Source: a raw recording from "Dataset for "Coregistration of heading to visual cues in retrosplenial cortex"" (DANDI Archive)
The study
The authors image calcium activity in posterior dysgranular retrosplenial cortex of awake head-fixed mice in a round, air-floated chamber with visual cues on its wall, asking how this cortex aligns the sense of heading with landmarks. The collection covers local excitatory neurons and axons from the anterodorsal thalamus or higher visual areas, with several ways of changing heading.

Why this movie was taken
One of many recordings, not chosen for its content. Male mouse SKKS092; two-photon imaging of anterodorsal thalamic axons labelled by GCaMP virus (file: GCaMP6s); stray labelled cell bodies or dendrites may show. Brightening reports calcium rises. A motor turns wall and floor around the mouse; the star-and-bar pattern repeats every 180°. First rotation block; lighting is only given as per protocol. Heading starts at 65° and increases about 20° per second; full turns end at 18.4, 36.6 and 54.8 s. Left: fluorescence; right: dF/F against each pixel's 25th percentile. 150 frames, 0.4 s apart (4 raw frames averaged, assuming 10 frames/s; file states about 20), excerpted from a longer recording. Pixels 1.82 µm. Sideways motion corrected; focus shifts remain; bleaching uncorrected. Cue positions not recorded.

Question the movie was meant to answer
Does activity of these axons vary with heading relative to the chamber and its repeating pattern, and if so, how?

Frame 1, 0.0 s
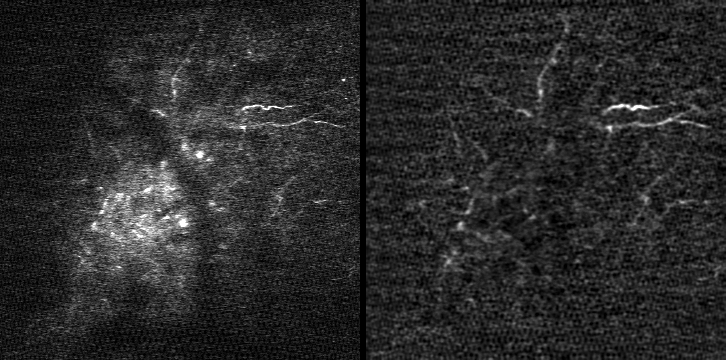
Anterodorsal thalamic neurons carry the head-direction signal to retrosplenial cortex, where their axons meet visual input about landmarks. In freely moving rodents, each such cell fires around one preferred heading, updated by vestibular and self-motion signals and corrected by visual cues. Here the head is fixed and the chamber turns, so the vestibular organs report no rotation, and the moving wall, perhaps with stepping on the turning floor, must do the updating. Rotation experiments in rats suggest that visual landmarks keep preferred headings stable while vestibular input keeps firing directionally selective (PMC9770022), so tuning may be looser here. The pattern repeats every 180°, which makes a useful test: an axon following a single, unambiguous heading should peak once per turn, while one following the view alone should peak twice.

At the starting heading of 65°, a small subset of fibres is already active. Two long, thin processes running side by side have GCaMP well above their own baselines, the wavy one most strongly, and a beaded fibre nearer the midfield and short pieces along the patch's outer edge are raised more weakly. The beads are probably boutons. Most of the field is near baseline, including most of the densely labelled patch, whose brightness therefore mainly reflects indicator content or resting calcium. Sparse activity fits a population in which few cells prefer any one heading, but one frame cannot show tuning. Segments that light up together may also belong to one branching axon.

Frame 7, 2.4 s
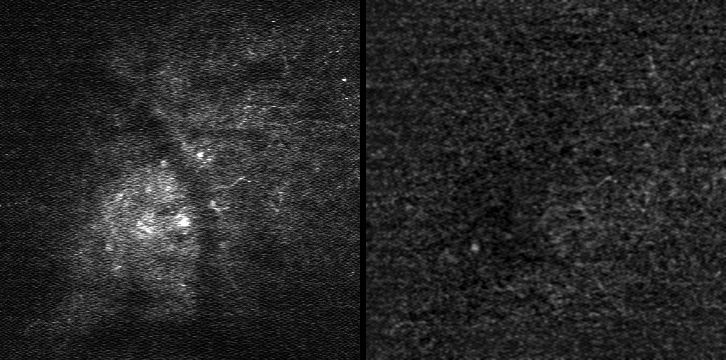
The fibres that were active at the starting heading fall silent as the chamber turns to roughly 110°. GCaMP in the wavy process and its straight neighbour fades steadily over about two seconds and is almost at baseline now. That pace is compatible with firing that stopped early and left slowly decaying GCaMP6s signal, so the headings at which these fibres actually fired may be narrower than the fading suggests.

Other segments rise between about 70° and 90°: an oblique process beside the wavy fibre and short midfield pieces. They then fade too, and a single spot in the dense patch, possibly a bouton, appears later and persists. This staggered order is what axons with different preferred headings would produce.

However, the fine puncta of the patch also blur, so the focal plane probably moved. Focus may explain part of these changes, including some of the initial brightness I read as activity. Recurrence at the same headings on later turns would favour tuning.

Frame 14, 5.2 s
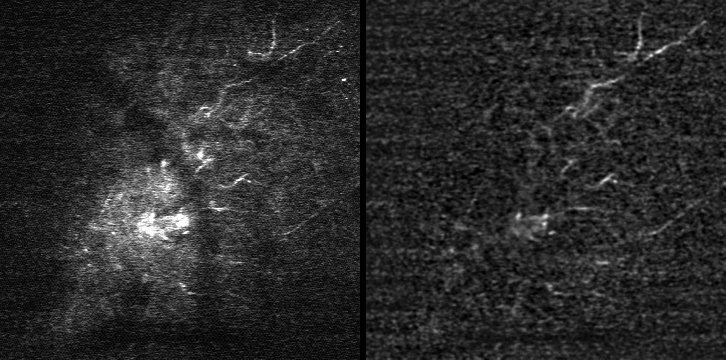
New groups of axons are recruited in sequence as the heading moves from about 110° to 167°, while the first fibres stay quiet. A straight oblique fibre rises near 130°, is strongest near 145° and then fades. Short midfield segments and spots in the dense patch come up around 145° and remain raised. Between 4.8 and 5.2 s, at about 160-167°, GCaMP appears along a long process and its side branch farther from the patch. The joined segments probably belong to one arbor, because a spike train would invade all its branches almost together.

One midfield segment was faintly visible at 110° before brightening strongly, so it may have been active more than once.

A focus shift alone would not easily explain one fibre fading while nearby segments stay sharp, which strengthens the case for staggered firing. Still, the dark band beside the patch is less distinct by 5.2 s, so focus may contribute to the long process's abrupt appearance. One pass cannot separate heading tuning from a response to the passing pattern.

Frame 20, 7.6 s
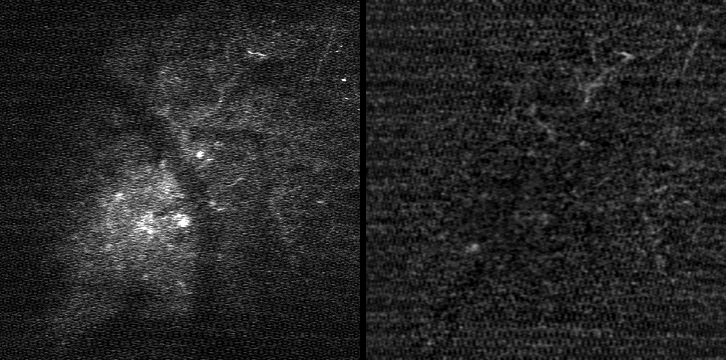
Most of the axons recruited around 145-167° go quiet as the heading passes about 180-200°, and only a few segments replace them. The long process and its side branch stay raised until about 6.0 s (182°), then fade together. This supports their belonging to one arbor, although its midfield end dims sooner. The straight oblique fibre outlasts it, to about 190°. Small processes in the outer part of the dense patch rise near 175°, leaving one spot, possibly a bouton, that persists.

By 7.2 s (206°) the field is almost silent. A gap in the preferred headings sampled here could explain that, but the patch's fine texture changes sharply at this point, so a focus shift probably contributes. The short distant pieces at 7.6 s (214°) follow the same course as faint pieces already raised near 159°, so they are returning rather than newly recruited. Renewed activity or the return of their depth could bring them back; the faint fibre farther out could be either too.

The pattern has not yet repeated its starting view; that comes near 245°.

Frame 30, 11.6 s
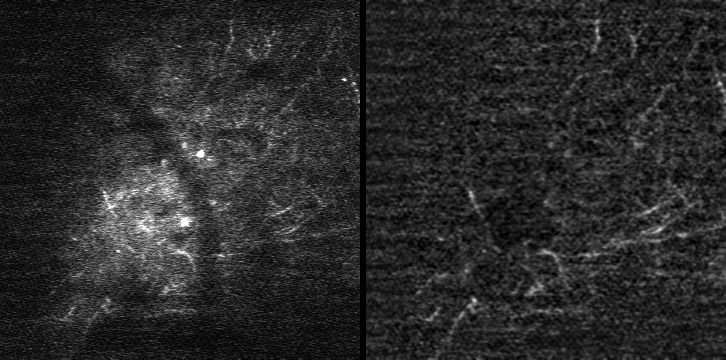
More axons join in as the heading passes about 250°, ending the near-silence. A short oblique fibre peaks alone near 237° and fades. Two parallel processes then emerge at 9.6 s (253°), peak at 10.0 s (262°) and fall to about half within a second, with linked fine branches that probably belong to the same one or two arbors. The hooked end of this arbor, and probably part of its lower fibre, follow the course of the straight oblique fibre that peaked near 144°. At least part of it was therefore active twice in this turn, roughly 120° apart, which fits neither one narrow preferred heading nor a simple response to a view that repeats every 180°. As the pair dims, a long process toward the dark band, a curved fibre at the patch's edge and processes beyond it rise, reaching about 292°.

The repeated view at 245° brings back no broad activity. The parallel pair peaks at the view equivalent to 82°, when the starting fibres were already fading, but GCaMP lag and the unknown history before the first frame make this a weak test of single-heading coding.

By 11.6 s the patch's interior falls below baseline while crisp new fibres appear around it, so tissue moving in depth probably exposes some of them. The pair's earlier rise and fall among still-sharp neighbours is better evidence of a calcium transient.

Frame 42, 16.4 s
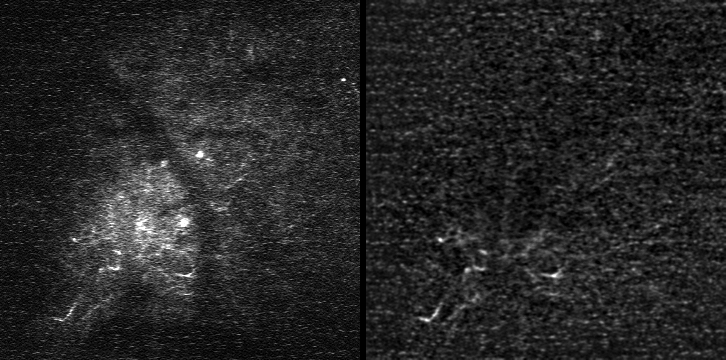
A branching set of processes at the patch's edge carries the strongest signal as the heading passes about 309-325°. The curved fibre brightens with branches crossing the dark band, peaks near 13.2 s and has largely faded by 14.8 s (357°). The joined branches probably share one arbor, but different routes sharpen at 12.4 and 13.2 s, and other processes around the patch vanish as its dark interior recovers. Tissue moving in depth therefore probably shaped much of this episode; stray dendrites are also possible.

A short midfield fibre gives a cleaner calcium transient: it peaks at 14.0 s (341°) and fades over about two seconds, as GCaMP6s would after brief firing. It follows the same course as the short midfield fibre that peaked near 151° earlier in this turn, about half a turn away, which is the spacing expected of an axon responding to the repeating view. That fibre was also raised near 80-90°, however, with no partner near 260°, so the match to the pattern is incomplete.

Activity then shifts to the lower patch edge by 15.6 s (12°) and outer processes by 16.4 s (28°). One bent outer process may overlap a piece already raised at 292°, so it may not have a single active heading. The return to 65°, at 18.4 s, will test recurrence.

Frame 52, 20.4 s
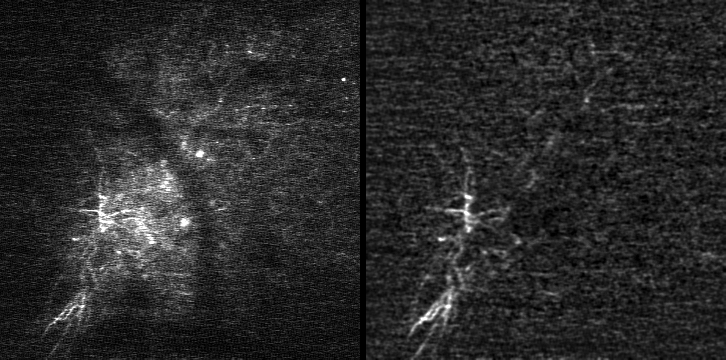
The thalamic fibres active at the opening heading appear to switch on again as the chamber returns to it. What look like the same wavy process and its neighbour are silent at 17.2 s (about 45°), light up together by 17.6 s and are strong at 18.4 s (65°). They then dim, leaving mainly one by 19.6 s (about 88°). The abrupt shared onset fits a common heading input or two branches of one axon, and the slower fading fits GCaMP6s decay. Their return after a full turn, without a reported response near 245°, favours one active heading over a 180° visual response, though this is only one repeat.

Around the patch, a branching arbor brightens abruptly by 20.4 s (about 104°). No such arbor was noted near this heading on the first turn, and patch texture changes with it, so tissue moving in depth probably contributes; stray dendrites remain possible. The bent outer process fades by 18.4 s and returns by 19.6 s, making a single active heading less likely for it.

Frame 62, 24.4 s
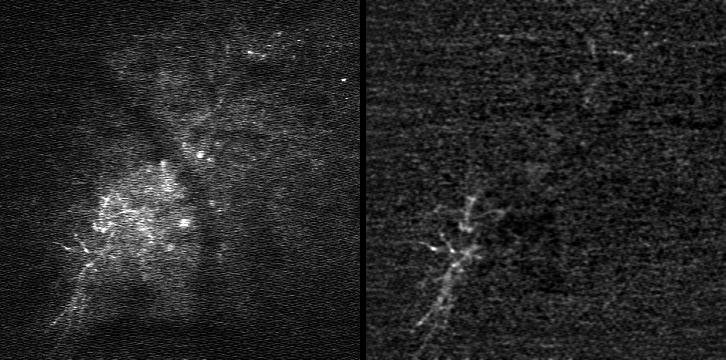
The branching arbor beside the patch holds high calcium from 104° to about 144° (22.4 s), then its trunk, side branches and distal fan dim together through 23.6 s (168°). A single brief burst decaying through GCaMP6s would probably not hold such a plateau, so its cell probably kept firing across a broad range of headings. Resting texture elsewhere in the patch is unusually steady from about 23 to 25 s, so the shared dimming fits one arbor losing calcium better than a loss of focus. By 24.4 s (184°) the fan has faded while short side branches appear along the trunk; a slow drift in depth may contribute. The thick trunk may be a stray dendrite.

The fibres that rose near 145-167° on the first turn do not return: the short midfield fibre, the puncta in the patch's core and the long process all stay near baseline. Only short distant processes appear at 168-184°, along the course of pieces that rose near 159° and again from 214° on the first turn. They also showed briefly near 101-109° on this turn, so they have no single narrow active heading. This weakens my tuning reading of that sequence, unless the missing axons have left the focal plane.

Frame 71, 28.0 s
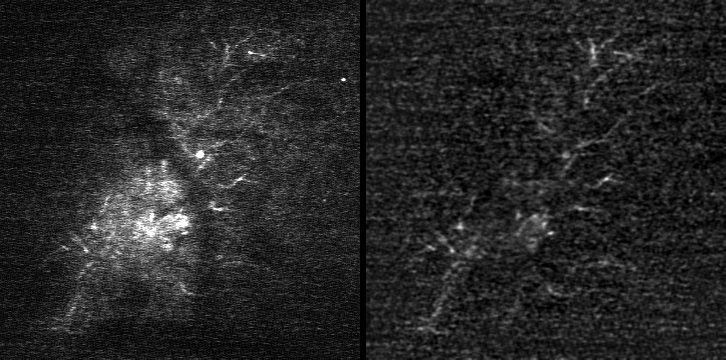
Calcium in the arbor beside the patch falls, rises again and falls, so it does not follow one smooth decay. Its trunk and side branches are strong at 24.8 s (about 192°), weak by 26.4 s (223°), crisp again at 26.8-27.2 s and dimmer by 28.0 s (255°). Renewed spiking could invade all branches together like this. Resting texture in the patch stays steady around this second rise, which favours calcium, although a small depth shift could still sharpen the arbor's outline.

Distant branching processes likewise fade by 26.4 s and reappear at 28.0 s, in what looks like the same place. If that is activity, they are active at two headings within a turn.

By 28.0 s, just past the repeated view at 245°, several midfield fibres and the patch interior have also brightened. They include the same short midfield fibre and core puncta that were active near 151-159° on the first turn, and the fibre was also active near 341°. These axons therefore do not keep one heading from turn to turn. A shared visual or arousal input could recruit them, yet the first turn showed no such response near 245°. The texture of the patch changes more than usual at this moment, so their depth coming back into focus is also possible.

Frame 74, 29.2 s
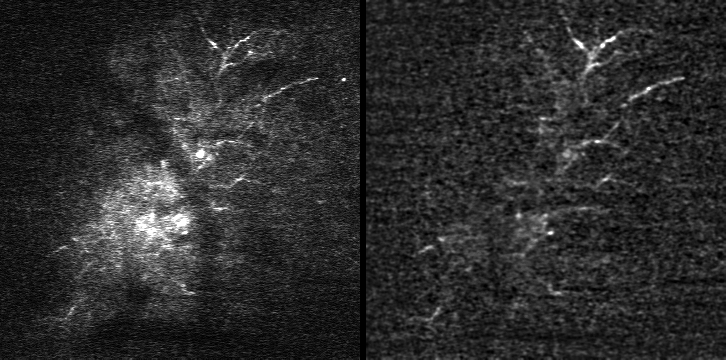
Two thalamic fibres far from the patch become strongly active as the heading passes about 263-279°, while the arbor beside the patch goes quiet. A forked process and a long beaded fibre, both faint at 28.0 s, brighten abruptly by 28.4 s and remain strong to 29.2 s. The beads are probably boutons, where calcium entry would drive transmitter release. A fainter link to the curved midfield fibre suggests some of these segments share one axon, though crossing fibres could look the same.

The timing is close to the parallel pair's peak near 262° on the first turn, but that pair ran elsewhere in the field. The fork and the beaded fibre were silent at this heading then, and the parallel pair is silent now, so neither shows recurrence after a full turn.

The short midfield fibre and the patch's core puncta peak together at 28.4-28.8 s (266-274°). The fibre stays visible and dims slightly as the fork and beaded fibre surge, which favours a calcium rise over focus alone. Yet the fork's side branches swap, and the arbor beside the patch breaks into fragments, so tissue moving in depth probably still contributes.

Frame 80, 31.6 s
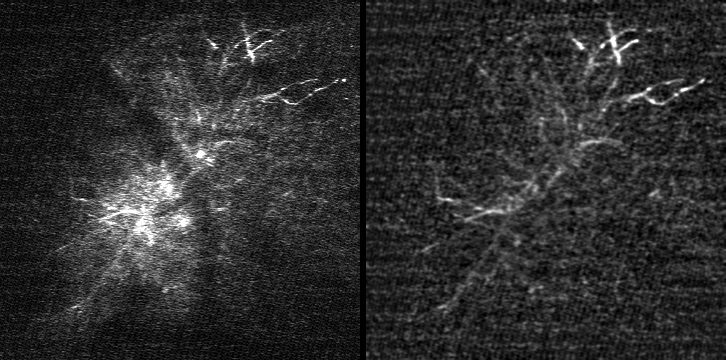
The forked process and beaded fibre hold high calcium from about 263° to 318°, much longer than one brief burst would probably sustain, so their cell or cells probably kept firing. As they persist, a branching process farther out rises near 305-313° and is mostly gone by 329°, rather quickly for GCaMP6s.

From about 310°, linked processes extend from the curved midfield fibre across the dark band into the patch and strengthen. Branches also crossed this band near 309-325° on the first turn, but along different courses, so this is not the same arbor recurring with heading. By 31.6 s (326°) a bright crossing process has appeared beside the fork, the beaded fibre has gained a looping partner, and new branches sharpen in the patch. The crossing process and the looping fibre follow courses of their own, while the fork and the beaded fibre have only begun to dim. So many processes appearing at once, as the patch's resting texture shifts more than usual, points to tissue moving in depth, with these processes probably already loaded with calcium.

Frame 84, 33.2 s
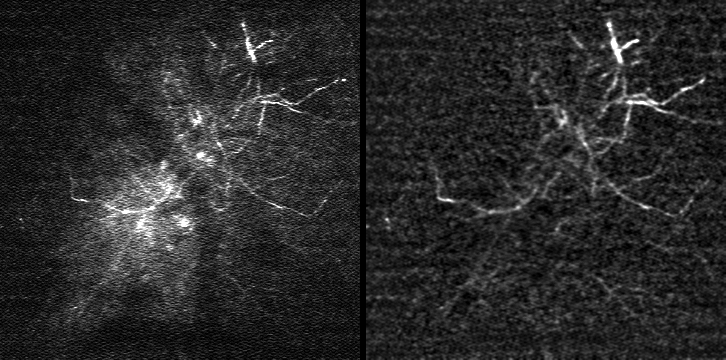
The active processes now look like one large, calcium-loaded arbor cut at changing depths, rather than a series of axons switching on with heading. Between about 326° and 358°, the curved midfield fibre and the link across the dark band fade. From 32.4 s (342°) a descending branch, a midfield trunk and a long sweeping process emerge, joining near the looping fibre. The patch loses its starry texture and dims meanwhile, so tissue movement probably exposes much of this network.

The thick crossing process, the looping fibre and a bent process at the patch's outer edge stay bright throughout, so calcium has not simply collapsed and reignited elsewhere. Sustained firing could keep the whole arbor loaded. The forked process and the beaded fibre, by contrast, fade over about two seconds, as GCaMP6s would after their firing ended. The network's converging, tapering branches would also suit a stray local dendrite, although the cell's identity cannot be settled here.

The network seen near 309-357° on the first turn ran along other courses, so nothing here clearly recurs with heading.

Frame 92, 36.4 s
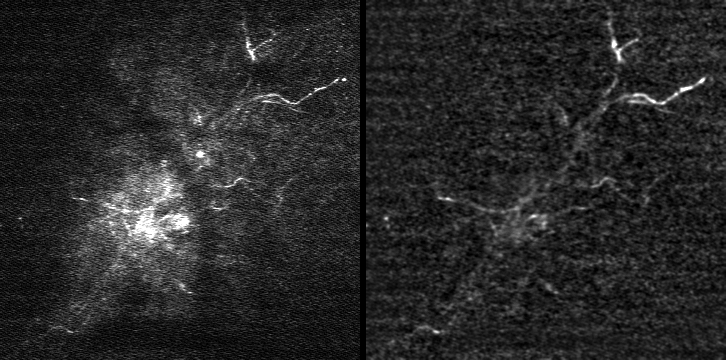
The large arbor beside and across the patch stays calcium-loaded from about 358° to 29° (34.8 s), then most of its inner branches disappear. The descending branch goes by 35.2 s and the long sweeping process by 36.0 s. The trunk becomes a soft, broad band still running from the crossing process toward the patch, as an in-focus process would if it slipped out of the focal plane. Falling calcium may contribute, since the crossing process also dims.

The looping fibre remains strong and even brightens distally. Raised since 31.6 s, its signal already spans about 95° of heading, even before any slow GCaMP6s decay is counted. The fork and the beaded fibre that preceded it are now dark.

By 36.4 s (about 61°), the short midfield fibre and the puncta in the patch's core brighten again, with faint pieces farther out. They began to rise near 250-258° on their last bout, so here the same set returns about half a turn later, as a response to the repeating view would. The opening pair was active at this heading on both earlier passes, yet its course stays dark now. Its preference for 65° therefore failed its third test, unless those fibres have left the focal plane.

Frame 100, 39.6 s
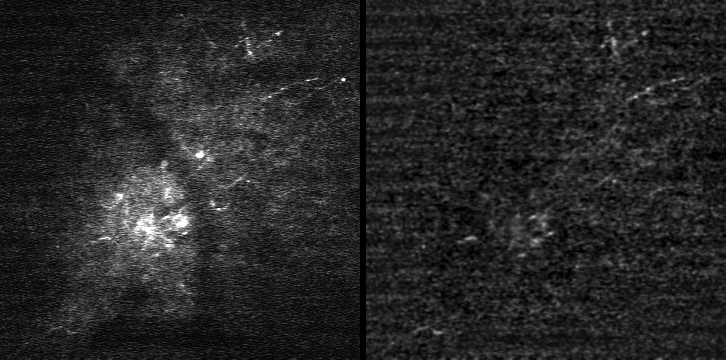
Calcium appears to drain from much of the active arbor as the heading passes from about 61° to 124°, after one last spread of visible branches. By 37.6 s (85°), a side branch at the looping fibre's bend and several midfield branches farther from the patch have appeared; the farthest is the branching process seen near 313° on the second turn. The short midfield fibre and the core puncta peak at 37.2-37.6 s (80-88°), close to half a turn from their last peak near 266-274°. The opening pair still shows nothing.

From about 38.0 s, the crossing process, the looping fibre and these new branches dim together, largely in place, over roughly 1.5 s. That fits spiking that ended and GCaMP6s decaying, especially as a midfield bright spot and the patch stay visible. At 39.6 s the fork's pieces and the straighter beaded fibre, dark for several seconds, begin to reappear beside the fading crossing process and loop.

The arbor beside the patch, bright from 104° on the second turn, does not return here, weakening simple heading tuning for it.

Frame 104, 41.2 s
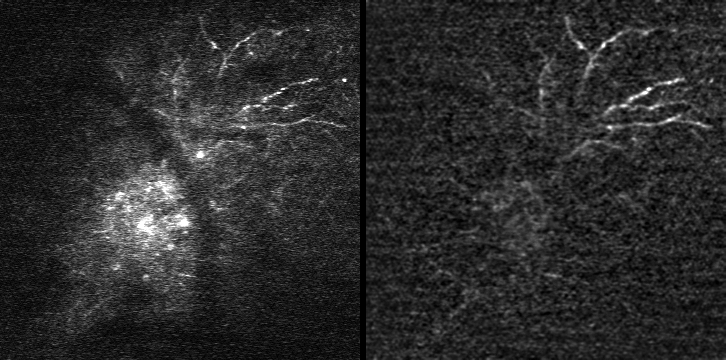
Calcium rises again in the forked process and the beaded fibre as the heading passes about 132-148°, some seven seconds after they faded. Both brighten by 40.0 s and stay strong through 40.8 s, while a faint link to the curved midfield fibre appears. Renewed spiking in one connected arbor would light its branches together like this, and the steady midfield bright spot mildly supports a real rise. Their first bout began near 263°, so activity here argues against a single narrow preferred heading.

At 41.2 s (about 156°), the opening pair switches on: two long fibres beside the beaded one follow the same courses as the wavy fibre and its neighbour that were active near 65° at the start and at 18.0 s. On this turn they were dark at 65° and fire roughly 90-100° later. Either their preferred heading has slipped relative to the chamber, or they follow something other than heading. Midfield texture changes unusually strongly at this moment and the patch resolves into discrete puncta, so tissue moving in depth may help expose them.

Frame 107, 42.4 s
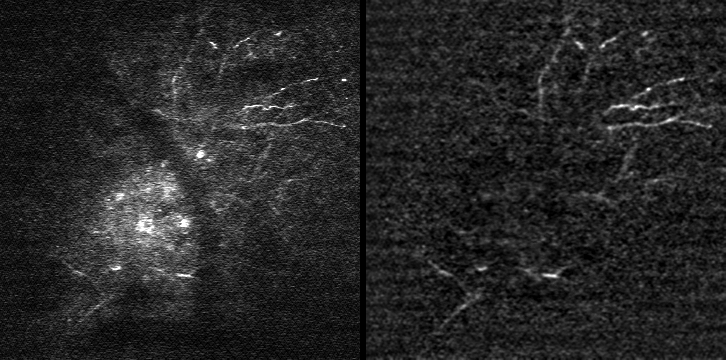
The opening pair keeps high calcium as the heading moves from about 156° to 180°, while small processes at the lower edge of the patch join in. The wavy fibre peaks near 41.6 s as the beaded fibre above it dims, and its straight neighbour stays bright. The beaded midfield fibre that accompanied the pair at 65° on the earlier passes also strengthens, appears to reach the fork's outer tip, then dims by 42.4 s. The same three fibres rising together again suggests one axon or a shared input, now at a different heading.

A short segment at the patch's lower edge brightens by 41.6 s and holds, along with bent and oblique processes beyond it. It is the segment that was active near 12-28° on the first turn, so it too is active at headings far apart.

The fork loses its stem and breaks into pieces that stay bright, as an arbor tilting out of the focal plane would, rather than one losing calcium throughout. With the patch interior darkening and a faint oblique midfield process emerging, depth movement probably still shapes part of this sequence.

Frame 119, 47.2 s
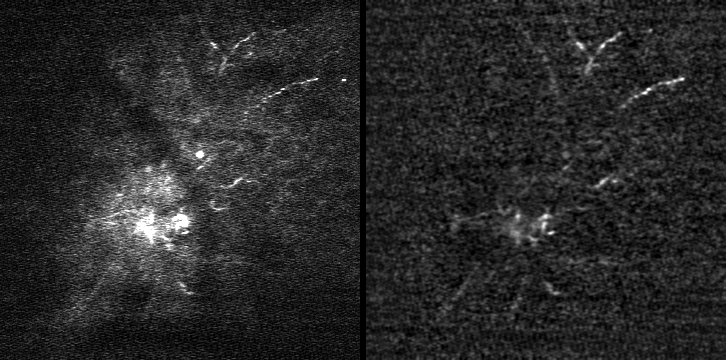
The thalamic fibres fall almost silent together, then some regain calcium as the chamber turns from about 180° to 275°. The pair, the beaded fibre and the fork dim in place through 43.2 s, and by 44.0 s (211°) only faint traces remain, a pace compatible with spiking that stopped and GCaMP6s decaying. The midfield bright spot stays visible, and resting texture shifts mainly near 44.0 s, after most of the fading, so a gross loss of focus is unlikely to have caused it. The field was also quiet near 206° on the first turn, and several arbors were weak near 223° on the second.

The beaded fibre returns first, by 45.6 s (243°), with a midfield process. The fork follows and regains its stem by 47.2 s. Both also surged near 263-279° on the second turn, making this the clearest recurrence for them, although their activity elsewhere still rules out one narrow preferred heading.

The core puncta of the patch and the short midfield fibre brighten from 45.6 s, near the repeated view, and peak at 46.8-47.2 s (270-278°). They are the same ones that peaked near 266-274° on the second turn and near 80-88° at the start of this one, so they have now risen three times at about half-turn spacing. A view-driven or periodic arousal input could do this. The midfield's resting texture partly returns with them, so a recurring focal plane could contribute.

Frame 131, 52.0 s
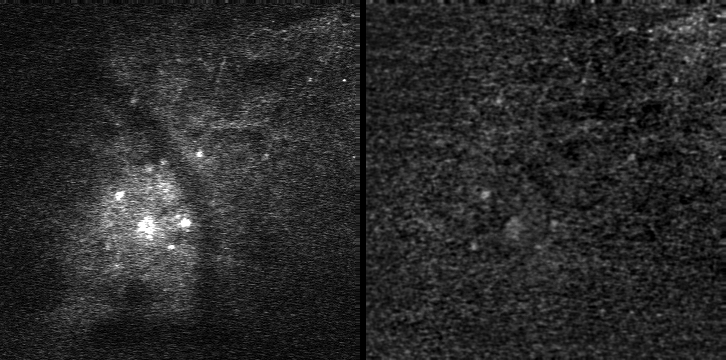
A branching network lights up as the heading passes about 306-338°, then falls almost silent by 10°. From 48.8 s, branches appear around the fork, across the midfield and toward the patch. They spread by 50.4 s into a converging arbor whose branches reach the distal field. Broad spreads also came near 309-325° and 310-358° on the earlier turns, but apart from the fork and the beaded fibre the branches now follow different courses. What recurs is a spread of activity in this part of the turn, not one tuned arbor. Different branches sharpen at 49.6 and 50.4 s, so tissue moving in depth probably exposes some of them.

The beaded fibre stays active from about 243° to 338°, then fades with the network over roughly 1.5 s. Falling calcium fits that pace. However, the midfield spot shrinks, texture brightens at the distal edge, and a compact spot in the patch, visible by 50.4 s, outlasts the branches, so focus probably contributes. On the second turn this fibre was active over a similar range, from about 263° until it faded near 345°, so this bout recurs with heading; its silence on the first turn and its extra bout near 143° do not fit a stable preference.

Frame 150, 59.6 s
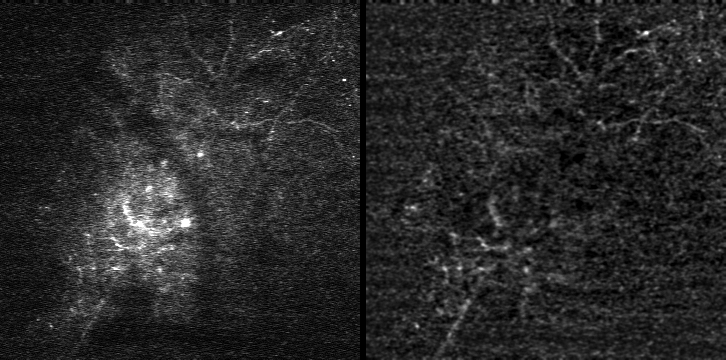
Calcium returns after the silence in a staggered order: first in distal fibres, then in a branching arbor around the patch. Through about 33° almost nothing is active. Near 57° (54.4 s) a distal segment and a midfield one brighten, and both remain up at 89°. They do not follow the courses of the opening pair, which stays dark, so the pair misses its starting heading for a second turn running. The midfield segment may be a piece of the looping fibre. By 55.6 s (83°) the lower-edge segment of the patch also returns; it was last active near 166-180° and before that near 12-28°.

By 57.2 s (about 113°) branches around the patch form a trunk, side branches and an outer fan, which hold through 136° and partly dim by 160°. An arbor was active beside the patch from 104° to 144° on the second turn, but its branches ran differently, so this is not the same one recurring. Resting texture in the patch is steadier now than at almost any other time, favouring a true calcium rise over movement in depth. The thick trunk keeps a stray dendrite possible.

At 59.6 s (about 160°) fine midfield and distal branches emerge, several along the courses of the network active near 340-348° late in the third turn, close to half a turn earlier. Across the movie, fibres do come back, but at full-turn, half-turn and unrelated spacings, so heading alone does not predict when.

